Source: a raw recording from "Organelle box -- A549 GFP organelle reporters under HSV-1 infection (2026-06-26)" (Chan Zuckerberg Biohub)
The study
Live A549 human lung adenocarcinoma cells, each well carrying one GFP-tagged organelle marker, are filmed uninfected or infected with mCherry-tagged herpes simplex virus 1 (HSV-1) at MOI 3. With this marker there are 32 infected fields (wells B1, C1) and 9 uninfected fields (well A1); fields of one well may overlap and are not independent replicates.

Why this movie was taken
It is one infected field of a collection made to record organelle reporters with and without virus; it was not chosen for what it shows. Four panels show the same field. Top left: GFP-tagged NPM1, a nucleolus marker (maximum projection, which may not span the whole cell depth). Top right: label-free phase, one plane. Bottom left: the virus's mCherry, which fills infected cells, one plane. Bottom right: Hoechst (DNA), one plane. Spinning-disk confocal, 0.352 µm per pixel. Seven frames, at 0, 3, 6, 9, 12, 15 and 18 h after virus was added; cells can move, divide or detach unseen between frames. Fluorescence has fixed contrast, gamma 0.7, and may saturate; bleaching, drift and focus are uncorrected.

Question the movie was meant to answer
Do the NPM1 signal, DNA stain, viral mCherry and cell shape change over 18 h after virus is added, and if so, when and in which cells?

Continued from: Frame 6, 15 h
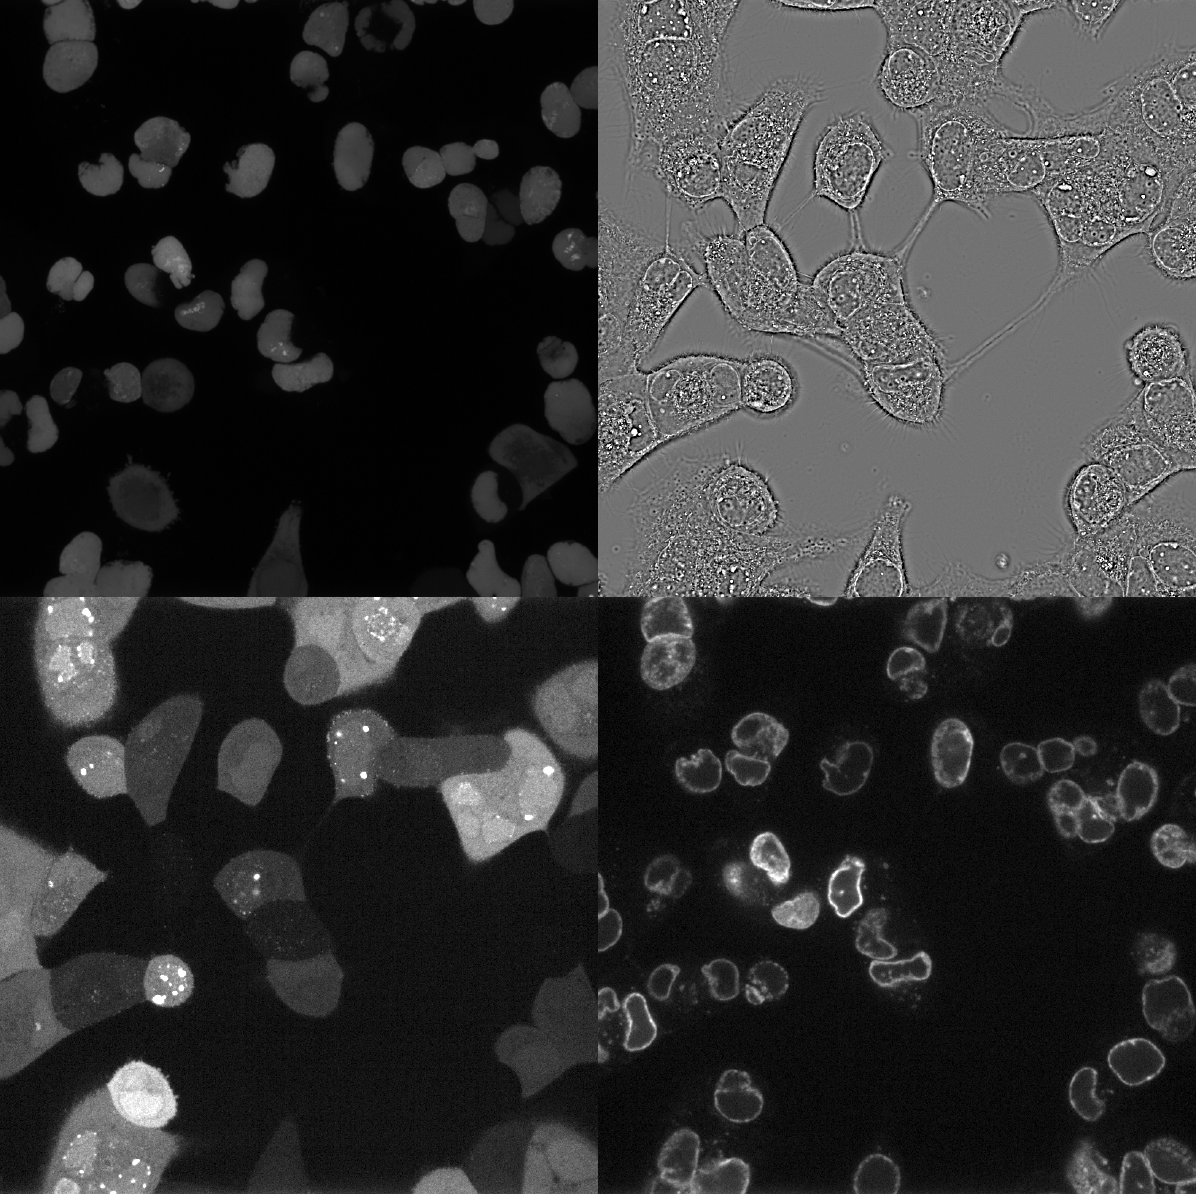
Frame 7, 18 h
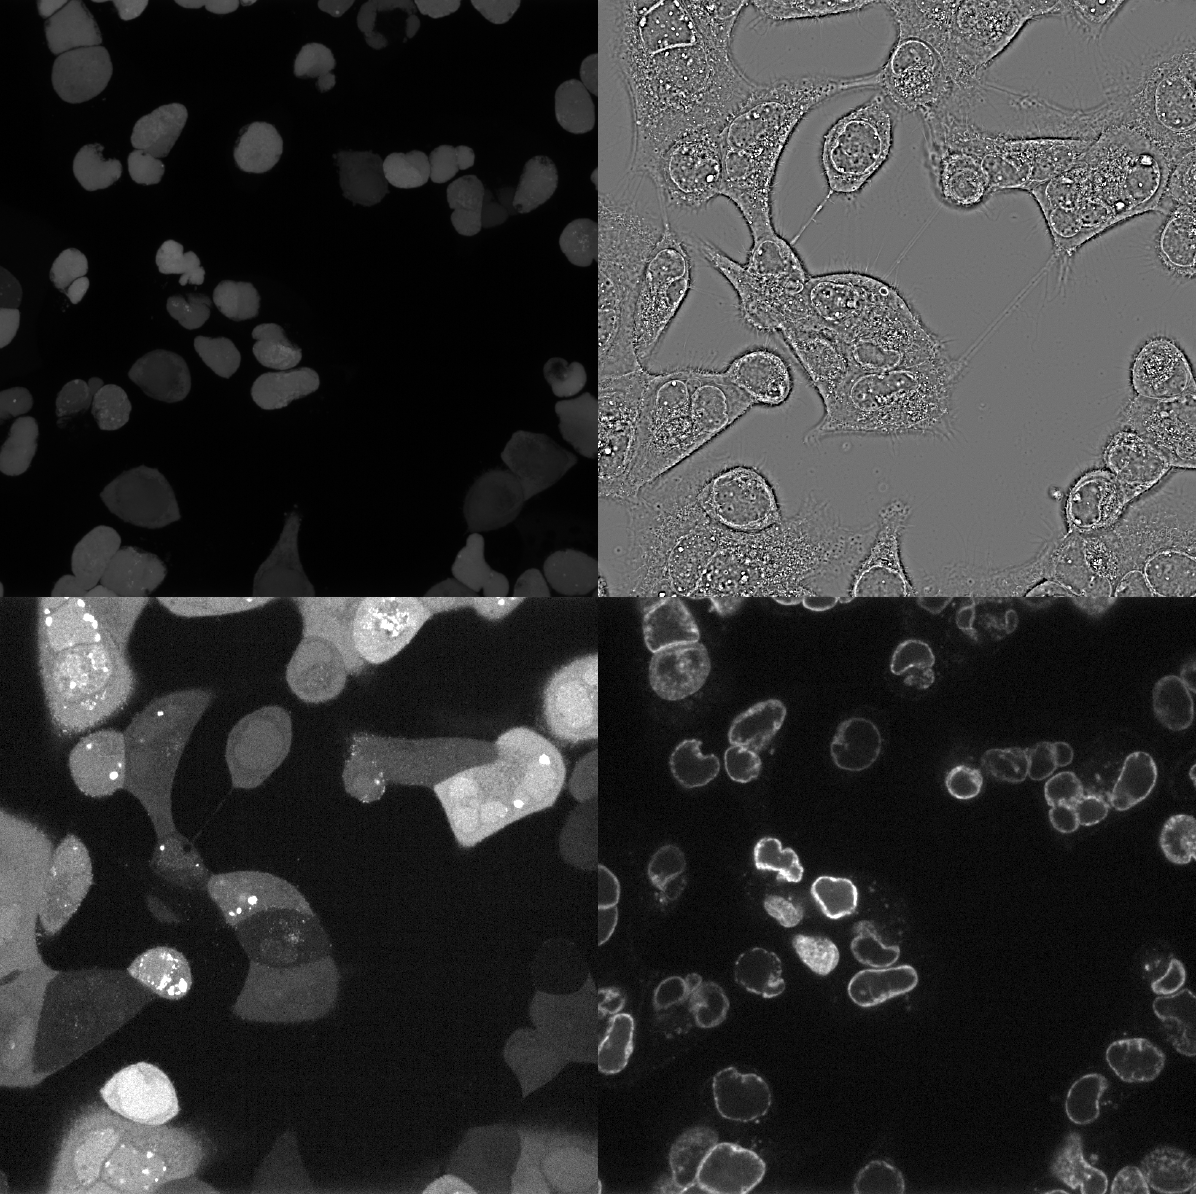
Nuclear breakdown is spreading cell by cell rather than sweeping the field. In the upper-middle mCherry-positive cell attached to the elongated one, the large oval nucleus has shrunk to a small, bright-rimmed sphere, its Hoechst cross-section falling from about 280 to 120 µm², while NPM1 has spread through the cell and lost about two-thirds of its summed signal. Its mCherry is almost as bright as before, so wholesale rupture of the cell is unlikely; envelope leakage with early death is likelier, though neither is directly marked. At lower right, another cell has released its NPM1 around a persistent Hoechst-stained nucleus without detectable mCherry, keeping most of the signal. Its chromatin had been rimmed and its NPM1 dispersed since 9 h, a pattern absent from the uninfected fields, so it may be infected with mCherry below detection; release alone still cannot be assigned to viral expression.

In the central cluster, another nucleus has lost its granular NPM1 and moved chromatin to a sharp rim as its cell gained faint mCherry and dots. Nearby mCherry-negative nuclei still have filled chromatin, but their NPM1 bodies are less distinct. The isolated oval cell's nucleus remains brighter in mCherry than its cytoplasm, as at 15 h. Most infected cells remain attached, and some in the lower central group have respread, so nuclear remodelling does not require immediate detachment.

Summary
NPM1 helps maintain the nucleolus, while HSV-1 uses the same nucleus for transcription and replication. At 0 h most cells had bright NPM1 bodies and no detectable mCherry. Many nucleoli had become granular by 3 h, before visible viral expression. At 6 h mCherry appeared in a few cells with nearly uniform nuclear NPM1; it surrounded about half of nuclei at 9 h and four in five at 12 h, many of which had lost nucleoli and had chromatin at the nuclear rim. Growing replication compartments probably displace this chromatin, although they were not labelled. Cells also retracted or rounded from 6 h, opening wide gaps by 9 h, but many stayed attached and some respread. From 12 h mCherry formed nuclear patches, which then grew more even, and cytoplasmic dots in some cells. At 15–18 h several cells released NPM1 into the cytoplasm around a persistent Hoechst-stained nucleus, and one nucleus shrank sharply, suggesting envelope leakage or early death. The central cluster changed last, cell by cell.

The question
Yes for when and where; partly for why. All four features change. NPM1 loosens at 3 h, mCherry appears at 6 h, and NPM1 dispersal with rimmed Hoechst becomes common in positive cells at 9–12 h. By 18 h no nucleus keeps strong NPM1 bodies. Shape changes begin by 6 h, including in negative cells. Three uninfected fields do none of this: through 18 h their nucleoli stay compact, Hoechst stays filled and cells close their gaps. Two other infected fields, one from each infected well, repeat the sequence. Bleaching and imaging stress are therefore not the main causes: mean nuclear NPM1 signal falls about 60% here but only about 7–22% uninfected, so some NPM1 is probably lost as well as dispersed. Within the field, central cells remodel as they gain mCherry while negative neighbours keep filled chromatin. Still unsettled is how virus acts before mCherry shows, since inoculum effects were not separated, and the uninfected fields share one well. mCherry-negative cells may be infected. Three-hour gaps limit tracking and timing.

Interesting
1. Chromatin can reach the rim before nucleoli fully disperse: one rounded cell had rimmed Hoechst with granular NPM1 at 9 h and nearly uniform NPM1 by 12 h. Compartment growth may precede final nucleolar collapse; in Vero cells enlarged compartments filled most of the nucleus but excluded the nucleolus (PMC6832731). Confidence is moderate, from few cells and one Hoechst plane. Test with labelled ICP8, faster volumetric imaging and a viral polymerase inhibitor.

2. NPM1 leaves the nucleus in cells with bright, faint or no detectable mCherry (15–18 h). The negative cell already had rimmed chromatin, so it may be infected too. A leaky envelope or death could act independently of viral protein load. In uninfected fields cytoplasmic NPM1 was seen mainly around division. The release is clear; its cause is not. Test with an NLS-tagged reporter, lamin imaging, a membrane-integrity dye and caspase inhibition.

3. Touching cells often keep different mCherry levels through 18 h, including the pair at lower left, whose difference narrows after 9 h but keeps a clear boundary. This argues against free cytoplasmic mixing there, so multinucleation need not mean viral fusion. Confidence is moderate: the shrinking cell and its elongated neighbour converge by 18 h, and earlier fusion remains possible. Test by mixing differently labelled cells before infection.

